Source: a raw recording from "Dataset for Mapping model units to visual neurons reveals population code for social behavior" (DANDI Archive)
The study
The authors ask how the types of lobula columnar (LC) visual neurons, which link the fruit fly's optic lobe to its central brain, together encode the sight of a female and guide male courtship. They combine silencing of LC types, a neural network model and calcium imaging.

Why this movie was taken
It is one of many recordings collected to measure visual responses in five LC types (LC6, LC11, LC12, LC15, LC17); the file does not say which type this is. A head-fixed male (4-7 days old) on an air-supported ball saw moving spots and an animated female on a screen to his right. The target is an optic glomerulus in the right hemisphere, where axons of one LC type converge. GCaMP6f brightens with calcium. Left: fluorescence; right: smoothed rise above each pixel's 25th percentile in this clip (black 0, white 83 raw units). Single-plane two-photon; 200 frames, 0.3 s apart (15 raw frames averaged), 0-59.7 s of an excerpt from mid-session. Sideways motion was corrected; depth motion and bleaching were not. Stimulus times and scale are not recorded; the view may be rotated or mirrored. The excerpt was not chosen for its content and may be uneventful.

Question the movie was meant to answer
Does calcium in the LC axon terminals change during the session and, if so, when, where and by how much?

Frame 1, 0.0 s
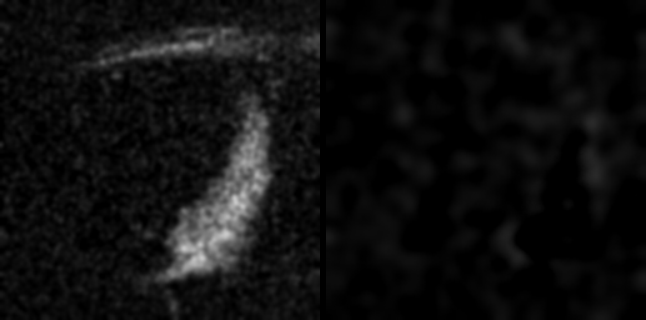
The curved, tapering body is probably the optic glomerulus, where axons of one LC type end together in a compact bundle. Each LC neuron spreads its dendrites over a small patch of the lobula and so views a small part of the visual field; dozens of such cells send axons here, where they synapse onto central-brain neurons. In other work, retinotopic order is largely lost or coarse inside most glomeruli, so the terminals report more about what is seen than where. When a preferred object crosses their receptive fields, the cells depolarise, voltage-gated channels admit calcium at the terminals, transmitter is released, and GCaMP6f brightens within a fraction of a second. The experiment asks whether moving spots or a fictive female drive this step in a male.

At this moment the terminals appear to be near rest. GCaMP6f outlines the whole glomerulus, as expected from resting calcium and abundant indicator, but its interior shows almost no rise above its own low baseline. Faint increases hug the margins, which a slight shift of tissue could explain better than local firing. The narrow process at the wide end may be axons entering or leaving; the separate strand beyond the tapered end could be neurites or labelled tissue at the brain surface.

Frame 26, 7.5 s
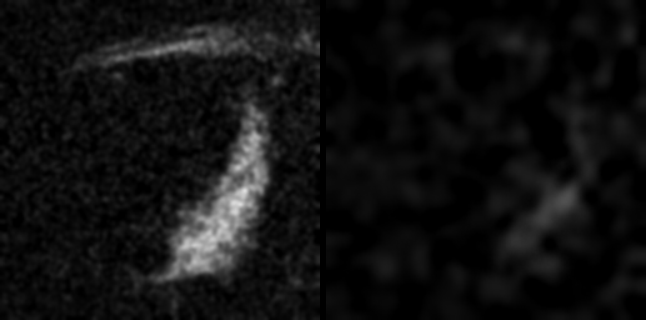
The LC terminals stay close to rest for most of this interval, with no glomerulus-wide calcium rise of the kind expected if a strong preferred stimulus recruited many of these neurons together. GCaMP6f shows only weak patches that change place from sample to sample. One in the middle of the glomerulus at about 5 s has gone by 6.3 s, so it is hard to tell from noise, although GCaMP6f could also decay that fast after a brief burst.

From 7.2 s the neuropil brightens slightly, by about 5%, and at 7.5 s a faint band runs along the interior of the middle and wide part, still far below the top of the scale. Because it lies inside the neuropil rather than along an edge, a sideways shift explains it less well than the marginal signals at the start. The fine process at the wide end and the separate strand are close to their usual brightness, so nothing points to a change in depth. A small calcium rise in a subset of axons is possible, but only a rise that persists or grows would favour firing.

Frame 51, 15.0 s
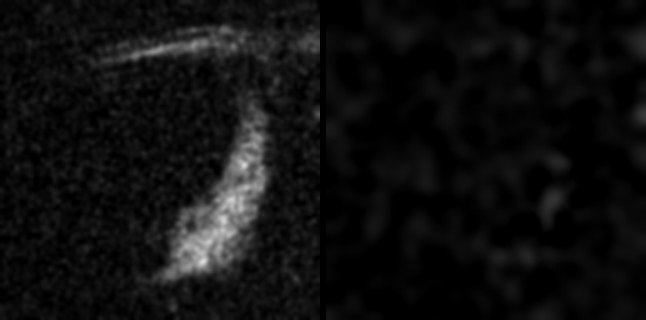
The LC terminals return to, and stay at, their low resting calcium; the band seen at 7.5 s lingers weakly through 8.4 s without growing. It has gone from most of the middle and wide part by 8.7 s, and only small, weak patches follow, in different places each time, including the short one in the middle at 15.0 s. A bout of little more than a second fails the test of a sustained rise, although modest firing in a few axons could also have been cleared this fast by calcium pumps and GCaMP6f unbinding.

The glomerulus as a whole sits at about its usual resting level in these samples, dipping a little below it only at 14.4 to 15.0 s. Either no preferred object is crossing the receptive fields, or this type responds too weakly to show. The fine process at the wide end lengthens and shortens without any matching rise in the glomerulus, so those changes are more likely small movements than firing.

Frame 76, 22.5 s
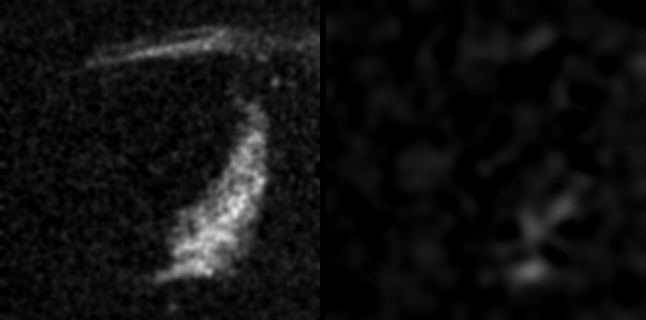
The LC terminals now show weak fluctuations that involve more of the glomerulus than before, but still no strong shared response. From 15.6 to 17.4 s, GCaMP6f is raised by about 5% through much of the middle and wide part, reaching into the tapered part at 16.2 s; it is almost gone by 18.6 s. A second faint rise spans the tapered to wide parts at 21.3 to 21.6 s, and by 22.5 s the signal is confined to a few patches in the wide part.

The two broader rises follow the shape of the neuropil, so modest input to many axons is possible, with pumps and buffers clearing calcium between bouts. However, the separate strand brightens during much of both and dims with the glomerulus at 18.6 s. A small depth shift would move the two together, so it explains these swings at least as well as firing, and without stimulus times neither can be tied to a visual object. The strongest patch at 22.5 s lies at the margin of the wide end, where tissue movement is a particular concern. It may be local firing in a few axons, but only persistence or recurrence there would support that.

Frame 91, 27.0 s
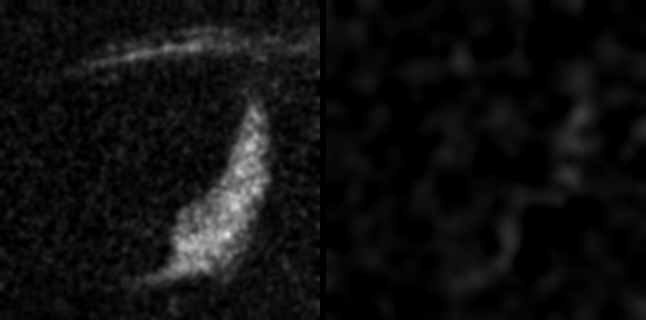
The LC terminals fall back toward resting calcium, and the strong patch at the margin of the wide end does not hold. It is gone by 23.4 s, returns at about half its strength for one sample at 23.7 s and is gone again at 24.0 s, so residual movement, noise or short bursts in a few axons all remain possible. From 25.2 to 26.1 s GCaMP6f is raised by about 3 to 6% through the middle and wide part, with patches in different places each time. That lasts longer than a single flicker and lies inside the neuropil, so modest shared input is possible, but the separate strand brightens slightly too and nothing builds further.

At 27.0 s the weak signal runs through the tapered part and along the concave edge of the wide part, continuing into the fine process, while much of the wide part's interior stays at or below baseline. The process extends farther than at 22.5 s and the separate strand dims. Signal at an edge together with these changes suggests a slight shift of tissue or focal depth more than calcium entry, although weak firing of a few axons in the tapered part cannot be excluded.

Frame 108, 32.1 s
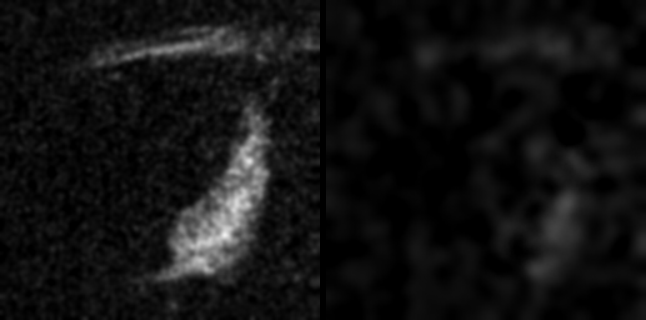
The LC terminals remain near rest until about 30 s, then the wide part shows weak, separate flickers that stay far below the top of the scale. The tapered-part signal seen at 27.0 s weakens by 27.9 s and returns faintly at about 28.2 and 29.4 s, fading each time. At 31.2 s GCaMP6f brightens inside the neuropil where the middle meets the wide part, drops back to baseline at 31.5 s, and at 32.1 s forms a broader patch nearer the convex side, with a second patch at the lower margin.

A modest calcium rise in a subset of axons is possible, because both patches are interior, but the return to baseline between them and their different places argue against one growing response. The separate strand outside the glomerulus also rises at 32.1 s, while the tapered tip has dimmed. A slight tilt or depth shift explains these opposite changes more simply than visual drive, and could contribute to the patch too. Continued brightening with a steady strand would favour firing.

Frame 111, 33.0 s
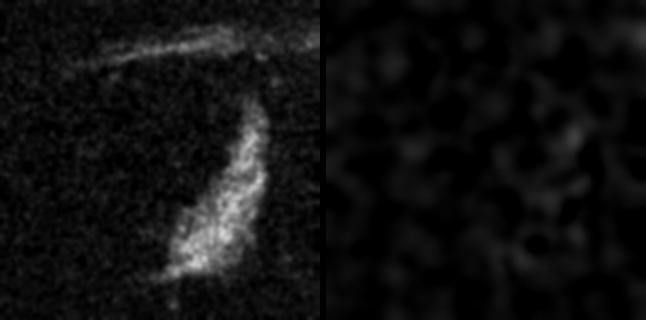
The LC terminals drop back toward rest within about a second, so the rise in the wide part does not grow into a shared response. At 32.4 s GCaMP6f has broken up into a small patch at the lower margin, a weaker one in the wide part's interior and another in the tapered part. At 32.7 s a faint curved band remains toward the convex side of the wide part, and by 33.0 s only scattered weak patches are left.

The separate strand loses most of its rise by 32.4 s just as the tapered part regains signal, reversing the earlier opposite changes, as a brief tilt or depth shift would. Yet some signal stays in the wide part through 32.7 s, so movement may not explain all of it. A short burst in a few axons, then cleared by calcium pumps, is possible, but the signal is too close to the sample-to-sample flicker to tell.

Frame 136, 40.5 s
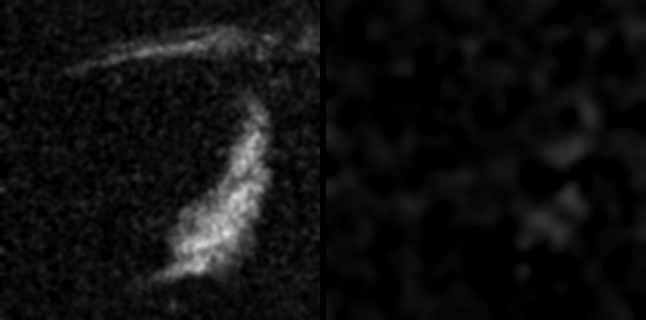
The LC terminals make weak, patchy fluctuations, then fall to one of their lowest levels so far, again without a shared response. A patch inside the middle of the glomerulus at 34.2 s has nearly vanished by 34.5 s; from 35.4 to 36.6 s GCaMP6f is slightly raised there again, though the patch shifts between samples, and at 36.6 s a separate patch appears in the wide part. These have largely gone by 38.1 s, and by 39.3 s nearly all of the neuropil is at or below its own baseline. Weak signal returns to the middle and tapered part at 40.5 s.

The recurring interior patch could be modest input to a few axons, and calcium pumps could clear it this fast, but it barely exceeds the flicker and the separate strand is raised in several of the same samples. The low at 39.3 s need not mean that firing stopped: the strand is at its dimmest then, and the fine process is longer than at 33.0 s, so a depth shift probably contributes. Bleaching alone cannot explain the partial recovery at 40.5 s.

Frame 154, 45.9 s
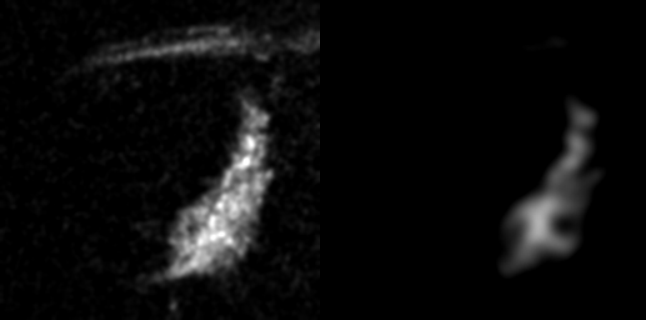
The LC terminals now produce the first clear, glomerulus-wide calcium rise of this movie. They stay near rest through 44.7 s, with the weak signal of 40.5 s fading. At 45.0 s GCaMP6f rises modestly inside the middle and wide part, and by 45.9 s the rise fills most of the neuropil, from the wide end to the tapered tip, far above the earlier flicker.

The background outside the tissue starts to darken at 45.0 s and grows steadily darker. This loss of stray light hides part of the rise, so the apparent dip at 45.6 s is not a fall in calcium. Measured against the background, the glomerulus is up by about 5 to 8% at 45.0 to 45.6 s and by about a quarter at 45.9 s, while the separate strand hardly changes. Neither a general brightening nor a simple depth shift explains this well. Many LC axons are probably firing together, admitting calcium through voltage-gated channels and releasing transmitter onto central-brain neurons. The darkening may itself be a dark object spreading over the screen, which would make visual drive likely, but this is a guess.

The rise is uneven: strongest in the wide part's interior and weak in a pocket toward its convex side. Axons may be recruited unequally, although a small movement of the tissue could also shape this pattern.

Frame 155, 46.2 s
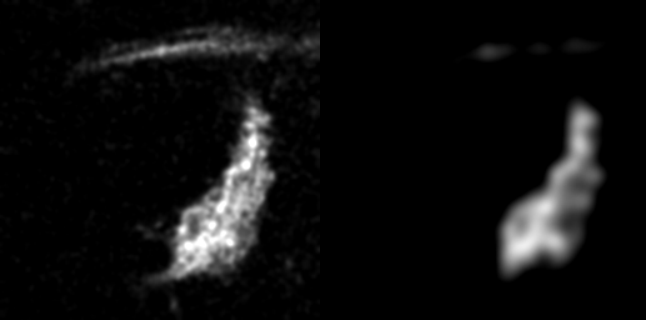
The LC terminals are still taking up calcium faster than they clear it, so the shared rise grows steeply rather than fading like the earlier flickers. In 0.3 s GCaMP6f climbs from moderate to near the top of the scale in parts of the wide end, and the tapered part, weak at 45.9 s, now rises strongly too. Growth this fast fits GCaMP6f following continued firing in many axons, probably with increased transmitter release onto their central-brain partners.

The strongest signal has spread from the wide part's interior to its concave side and end. The pocket toward the convex side fills in partly but stays weaker, and the middle's convex side also lags. That recurrence favours unequal recruitment of axons, or fewer active terminals there, over single-sample noise.

The separate strand rises too, by about a fifth once the darkening background is allowed for, against nearly half for the glomerulus. Slight movement may therefore contribute, or the strand may hold active neurites, but neither accounts for the much larger rise of the terminals. A visual object remains the probable, unproven, drive.

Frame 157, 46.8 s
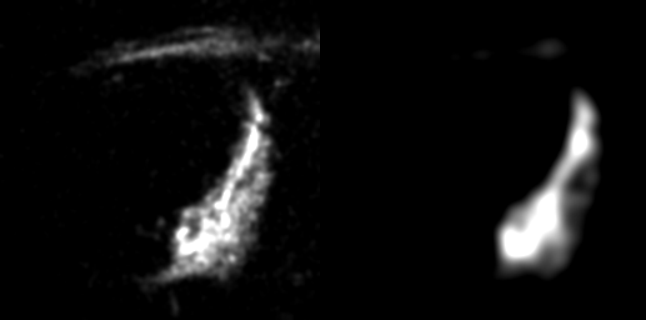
The calcium rise is now concentrating in a subset of the LC terminals instead of growing evenly. By 46.5 s, GCaMP6f reaches the top of the scale in the wide part's interior and in the tapered part. By 46.8 s the saturated zone spreads through the wide part toward the middle, and a strong streak along the concave side links it to the tapered part. Measured against the background, now at its darkest, the glomerulus as a whole is up by at least half, and its strongest sites are off the scale. Meanwhile the middle's convex side slips back, so the shared growth did not continue there.

The streak is thin and continuous in the fluorescence, like one axon or a tight bundle with strongly loaded branches in the wide part. Probably a few axons are firing hard while their neighbours' calcium is already levelling off or being cleared, as when an object crosses only some receptive fields. The tapered part looks narrower mainly because its core has doubled in brightness while its edges stay near rest. The separate strand keeps its shape, so this is better read as calcium in that fibre than as tissue moving out of the plane, though a small depth shift cannot be excluded.

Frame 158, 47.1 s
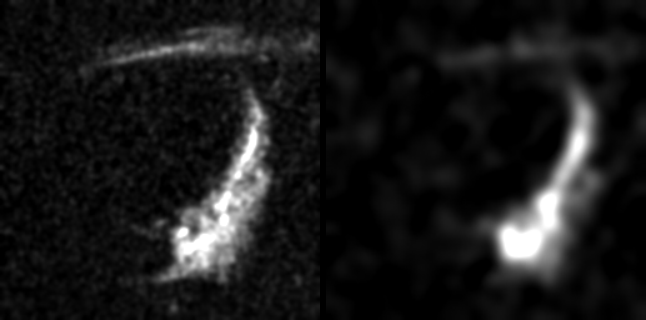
The LC terminals have begun to clear calcium, so the response is past its peak, although the strongest branches remain loaded. Within 0.3 s GCaMP6f drops below the top of the scale across much of the wide part's interior, and the single saturated zone splits into a patch at the wide end and a smaller one where the streak enters. The background jumps back to its usual level at the same moment, adding light everywhere, so the map hides most of this fall: measured against the background, the glomerulus has lost about a fifth of its rise. If the darkening was a dark object on the screen, that object has just gone, and the terminals start to recover as it does.

The streak persists on the same path, thinner and somewhat weaker, which supports a real axon or tight bundle feeding these branches. Its neighbours probably received less drive or stopped firing sooner, letting pumps and buffers lower their calcium, while the retained patches may reflect continued firing or simply a higher starting level, since saturation hides their peak.

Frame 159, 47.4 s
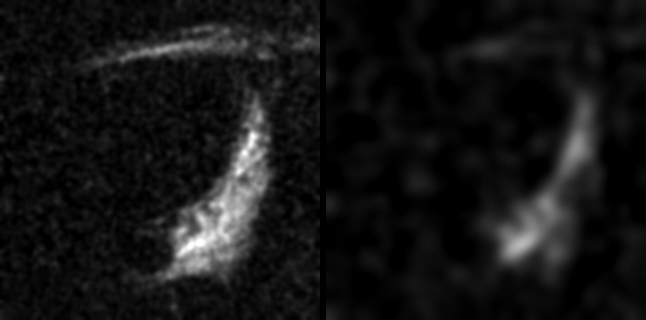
The LC terminals lose much of their calcium signal within 0.3 s, making this the fastest fall of the response so far. GCaMP6f drops from saturation to roughly two-thirds of the scale at the wide end, and to about half or less where the streak enters and along the tapered part. The true fall there is larger, because saturation hid the starting level. The background is now steady, so this is a real loss: over the whole glomerulus a little more than half of the rise has gone. The drive has probably stopped or weakened sharply, leaving pumps and buffers to lower calcium as GCaMP6f unbinds, with less transmitter release as a result.

A half-time just under 0.3 s is somewhat quicker than the 0.43 s reported for GCaMP6f in larval fly motor boutons after strong stimulation (PMC4846379), so a little movement may help, but no movement is required. The streak loses its contrast because its core falls faster than its edges, as expected if hard-firing axons stop. The strongest remaining signal lies at the wide end, as before, and the separate strand changes little, which favours clearance.

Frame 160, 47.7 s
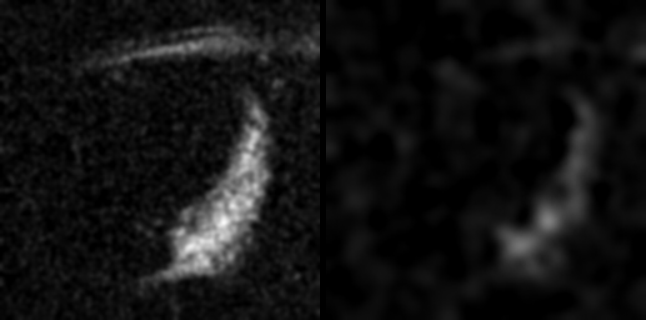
The LC terminals keep clearing calcium, and by 47.7 s the response is well into its decay. GCaMP6f falls from roughly two-thirds to under half of the scale at the wide end and by more than half along the tapered part, while the wide part's convex side, already weak, stays a little above rest. Over the whole glomerulus the rise shrinks by about 40% in 0.3 s, which fits calcium extrusion and GCaMP6f unbinding after firing has stopped or dropped sharply. The glomerulus, the separate strand and the fine process keep much the same outline, so this step needs no movement to explain it.

Clearance is uneven: a small patch where the middle meets the wide part does not fall, and now rivals the wide end. A few terminals there may still be firing or may clear calcium more slowly, but one sample cannot separate this from noise. The terminals are not yet at rest, as the remaining rise still follows the neuropil.

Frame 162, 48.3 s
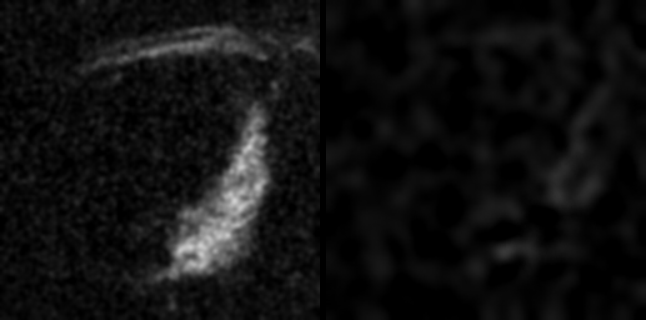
The LC terminals complete their return to near-resting calcium, so the shared response that began at about 45 s has lasted roughly 3 s. At 48.0 s GCaMP6f has lost most of its rise at the wide end and along the tapered part. By 48.3 s only faint signal remains in the middle, with a weak patch at the lower margin of the wide end, comparable to the earlier flicker. With little new firing, pumps and buffers have probably removed the remaining calcium, and transmitter release should have fallen with it. From 47.1 s the decline has been smooth, with a half-time of about 0.3 s, as expected of one response being cleared.

The patch where the middle meets the wide part outlasts its surroundings at 48.0 s, weaker and slightly displaced, then is gone at 48.3 s. Surviving a second sample makes noise less likely and briefly slower clearance or late firing more plausible, but not sustained activity. The separate strand and the fine process vary no more than they do at rest, so a depth shift is not needed for this last fall.

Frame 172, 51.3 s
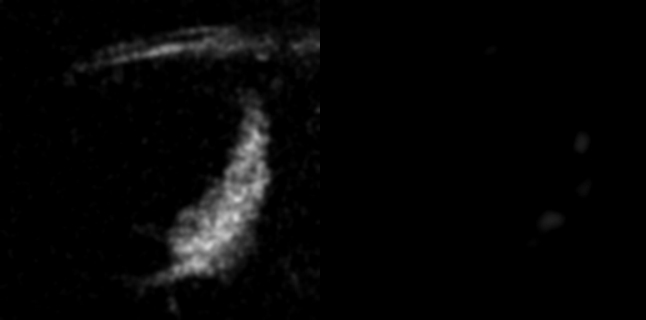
The LC terminals stay near resting calcium after their response, with no second shared rise and no sign of a lasting after-response. At 49.2 s GCaMP6f is faintly raised in the middle and tapered part. Weak patches remain there at 49.8 s, then shift and fade by 50.7 s, within the earlier flicker. Brief input to a few axons is possible but not shown.

The near-empty rise map at 51.3 s should not be read as the terminals falling silent, because the background outside the tissue darkens at the same moment, which points to less stray light or a detector offset change. The glomerulus itself keeps much of its brightness, and three small patches inside it still exceed their baseline despite that loss. Calcium there may therefore be steady or even slightly raised. If stray light comes from the screen, the darkening could mark a change of stimulus, but this is a guess; a rise at the next samples would support renewed visual drive.

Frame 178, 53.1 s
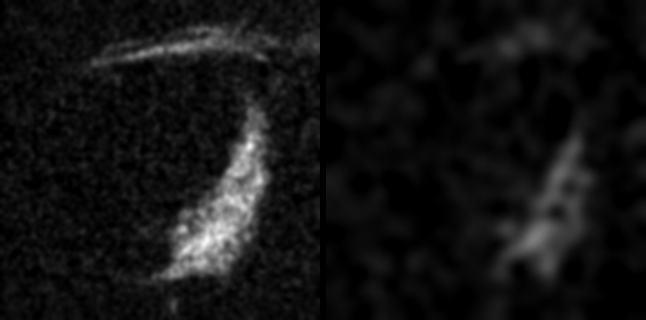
The LC terminals now produce a second calcium rise, weaker and patchier than the one at 45 to 48 s. GCaMP6f signal grows from a small interior patch at 51.9 s to a band from the tapered part into the wide part at 52.2 s. It dips slightly at 52.5 s, then strengthens to roughly half the scale at 52.8 s. The background stays dark through 52.8 s, so the map understates this rise; measured against it, the glomerulus is up by about 15%, roughly twice the largest earlier flicker. Recruitment of some axons is likely, and this meets the test set at 51.3 s for renewed drive. The dark spell lasts about 2 s, like the one during the first response, and similar spells of about 2 s occur in other flies of this dataset, which fits a timed stimulus, although no visual object can be identified.

The band resembles the earlier streak and lies mainly on the concave side of the middle, which revives the idea of one axon or tight bundle with strongly loaded branches.

At 53.1 s the background returns to its usual level, so the wider signal there does not prove further recruitment; calcium has levelled off. The separate strand brightens beyond the background change, so slight movement may contribute in that sample.

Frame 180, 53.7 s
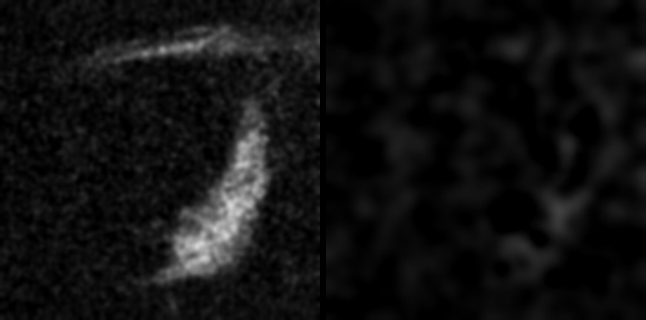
The LC terminals drop back close to resting calcium, ending the second rise after about 1.5 to 2 s, shorter and weaker than the first. By 53.4 s GCaMP6f has lost more than half of its rise along the band, leaving faint patches in the tapered, middle and wide parts. By 53.7 s a weak patch at the middle and traces in the wide part remain, within the earlier flicker. Drive to these axons has probably stopped, letting pumps and buffers clear calcium and transmitter release fall.

The decline follows the return of the background light, as in the first response, which suggests that the same kind of stimulus ended. Its first step is about as fast as the first response's steepest fall. The separate strand also dims from its high at 53.1 s, so a little movement may sharpen this fall. With a rise of only about 15%, the second event is less secure evidence of firing than the first, which filled the neuropil, but it stands clear of the earlier fluctuations.

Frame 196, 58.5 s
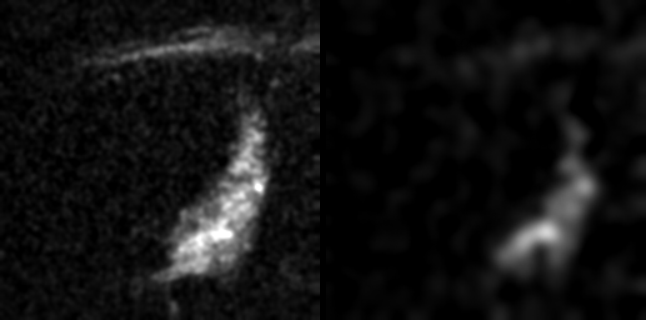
The LC terminals produce a third calcium rise, stronger than the second but confined more to the wide part and middle than the first. Weak rises come first, at 55.8 s in the middle and wide part and at 57.0 to 57.3 s from the tapered to the wide part, the latter reaching about 8% before fading at 57.6 s. Within the next 0.9 s GCaMP6f climbs to about four-fifths of the scale in an arched band inside the wide part and to about half in the middle, with little change in the tapered part.

The separate strand rises only slightly and the background dims a little, so a general brightening cannot explain this. Many axons are probably firing together again, which strengthens the case for repeated drive, perhaps visual.

Recruitment is again uneven. A notch beside the arch stays weak, much like the earlier pocket, whereas the middle's convex margin, which lagged in the first response, now holds a bright spot and its concave side lags. The tapered part keeps its usual width, so a different set of axons, perhaps driven by an object in another position, explains the new pattern better than a depth shift.

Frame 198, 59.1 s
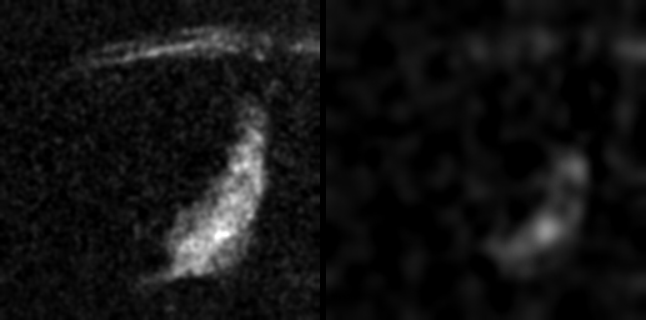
The LC terminals reach the peak of their third calcium rise at about 58.8 s, then lose most of it within 0.3 s. At the peak, GCaMP6f reaches the top of the scale where the middle meets the wide part, and the middle's concave side joins in while the tapered tip stays at or slightly below rest, so recruitment was still growing but only in part of the glomerulus. The glomerulus as a whole is up by about a quarter, roughly half of the first response. By 59.1 s the brightest site is down to roughly half the scale and most of the neuropil to a third or less. The background brightens slightly, so the map understates the fall. Drive has probably stopped or dropped, letting pumps and buffers lower calcium. The fall is about as fast as the steepest step of the first response, so clearance can explain most of it, with a small shift of the tissue possible.

The brightest site holds its place through all three samples, which favours strongly driven terminals there. It falls at about the same pace as its surroundings, so it gives no sign of slow clearance. The notch partly filled at the peak, so it is not a fixed silent zone.

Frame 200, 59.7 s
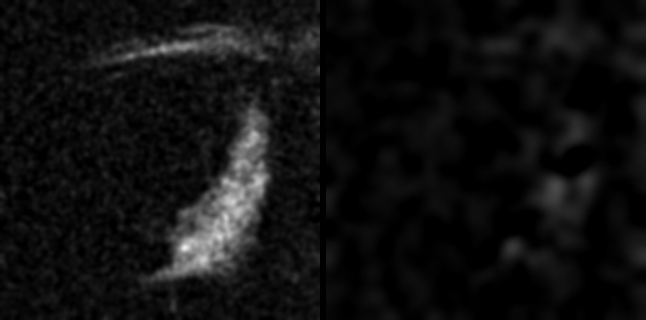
The LC terminals complete their third response, returning close to resting calcium about 2 s after it began. By 59.4 s GCaMP6f has lost its brightest site, where the middle meets the wide part, leaving weak patches at the middle's convex margin and in the wide part. By 59.7 s these have shifted and faded to flicker level, and a pocket near the base of the tapered part is at or below its own baseline. The smooth loss over about a second fits pumps and buffers clearing calcium once drive has stopped; the fine process is longer again than at 58.5 s, so slight movement may contribute.

Terminal calcium therefore changed during this minute: a strong rise through nearly the whole glomerulus, a weak band and a moderate rise of the wide part and middle, each lasting about 1.5 to 3 s. They peaked near 46.8, 52.8 and 58.8 s. The background light darkened for the last 2 s before each of the first two peaks and dimmed slightly just before the third, so a stimulus repeated every 6 s is the likeliest cause, though three events without stimulus times cannot prove it.

